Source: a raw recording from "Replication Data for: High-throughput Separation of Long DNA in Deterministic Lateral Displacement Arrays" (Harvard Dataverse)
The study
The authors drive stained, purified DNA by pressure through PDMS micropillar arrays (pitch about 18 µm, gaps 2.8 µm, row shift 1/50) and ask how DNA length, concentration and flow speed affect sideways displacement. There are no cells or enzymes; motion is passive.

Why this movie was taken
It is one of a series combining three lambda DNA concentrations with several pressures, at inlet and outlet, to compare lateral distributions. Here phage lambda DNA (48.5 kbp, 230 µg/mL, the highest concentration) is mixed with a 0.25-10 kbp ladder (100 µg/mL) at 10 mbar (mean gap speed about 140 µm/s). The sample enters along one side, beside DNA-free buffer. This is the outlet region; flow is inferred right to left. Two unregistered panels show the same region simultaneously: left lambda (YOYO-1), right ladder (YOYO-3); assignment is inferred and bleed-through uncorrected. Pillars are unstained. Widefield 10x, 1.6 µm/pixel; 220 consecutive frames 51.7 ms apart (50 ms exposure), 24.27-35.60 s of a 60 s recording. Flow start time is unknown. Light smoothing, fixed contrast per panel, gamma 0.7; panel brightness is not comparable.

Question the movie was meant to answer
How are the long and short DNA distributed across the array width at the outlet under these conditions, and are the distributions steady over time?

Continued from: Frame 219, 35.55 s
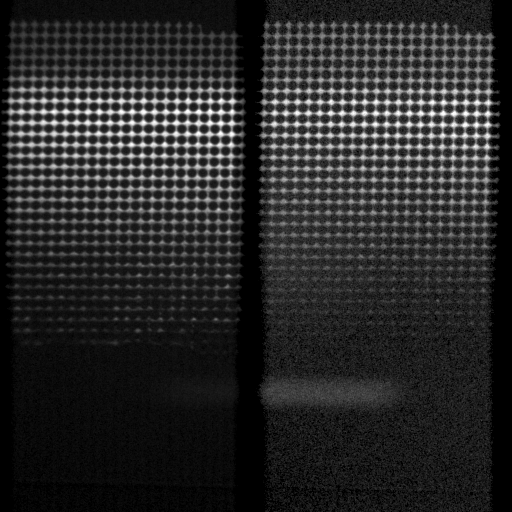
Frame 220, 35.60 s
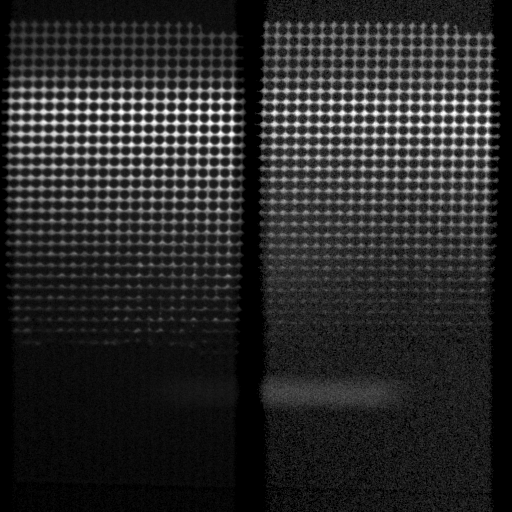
Lambda DNA and the ladder keep flowing with no change in distribution, as expected over one 52 ms frame: at about 60 µm/s, a carrier moves only some 3 µm, a sixth of a pitch. In the lane just inward of the farthest one, a bright lambda spot becomes fainter and more drawn out. This fits the start of another gap passage, but a single frame cannot separate stretching from blur or flicker. The ladder's faint outer spots vary no more than noise.

The recording therefore ends with both distributions broad, largely overlapping and steady for 11.3 s, while single carriers stretch, recoil and turn over beneath them. The ladder also brightens beyond its first few dim lanes, near lambda's abrupt edge. Bleed-through of about a quarter of the lambda signal would supply less than half of that rise, so the ladder probably shares the boundary, perhaps through crowding or the array's flow pattern. Choosing between these needs single-dye controls and matched dilute runs.

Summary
Pressure carries lambda DNA and shorter ladder fragments through a pillar lattice meant to bump large coils sideways while small fragments follow the flow. From 24.27 to 35.60 s both populations move steadily, keeping broad, overlapping profiles while individual lambda carriers come and go. In the sparse margin, tracked molecules or small clusters mostly average 40-60 µm/s. They creep while compact in the wide spaces, then draw out and speed up, probably at the gaps, about once per 0.3-0.4 s pitch (25.41-30.58 s). One carrier becomes a curved streak about 20 µm long at 28.72 s and gathers again within 0.1 s, so its deformation is reversible. Its slow spell (28.20-29.81 s) ends by 31.15 s. Carriers stretch out of step at some times and together at others, which fits local geometry better than pressure pulses. In the farthest lane, lambda repeatedly passes through one fixed gap into the next lane inward, from 26.6 s on and most clearly at 33.4-34.3 s; some of it then runs along that lane at 80-115 µm/s.

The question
The movie answers this largely for this one outlet view. Lambda is faint in about five lanes along one edge, rises abruptly, then declines to a patchy margin of discrete carriers. The ladder is also dimmer near that edge, peaks in the same lanes as lambda and fades more smoothly. Passing lambda carriers appear in the ladder panel at about a quarter of their lambda brightness. If that holds throughout, bleed-through explains up to about a third of the bulk ladder signal and nearly all of it in the outermost lanes; the rest still peaks in lambda's lanes, so the overlap is real and separation is poor. In a dilute run of the deposit (3.7 µg/mL, but at 100 mbar) the ladder instead peaks about eight lanes nearer the edge than lambda. Over 11.3 s, lambda's bulk lanes change by no more than about 4% and the ladder dims by about 3%, perhaps by bleaching, while sparse margin lanes vary by 10-30%. This demonstrates steadiness over that span, not longer. Without the inlet, net displacement cannot be measured; the dilute run differs in pressure, so concentration and speed effects cannot be separated.

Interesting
First, lambda changes lanes at a fixed site (26.6-35.5 s), near where the opposite edge gains a lane, as fluid running parallel to the channel should. There these coils follow streamlines despite relaxed sizes above the estimated critical size, perhaps because stretching makes them effectively smaller. Confidence is high for the crossings, low for the cause and for whether each is one molecule. Fast, higher-magnification tracking of dilute lambda, beside tracer beads, would test it.

Second, lambda stretches and gathers at each pitch (25.41-29.24 s). Repeated extension could weaken bumping. I am confident in the cycle, but less in true lengths or single-molecule identity because of blur. Strobed imaging at several pressures, with molecules sized by total intensity, would help.

Third, ladder and lambda may travel together. Both brighten beyond the first few dim lanes, by more than bleed-through would give the ladder. One margin carrier (24.27-28.9 s, about 62 µm/s) has nearly three times the ladder signal, relative to lambda, of other carriers. Overlapping lambda might carry ladder with it, inlet flow might set the boundary, or dye might exchange between molecules. Confidence is high for the patterns, low for any cause. Single-dye controls, ladder alone, dilute lambda at 10 mbar and inlet imaging would separate these.

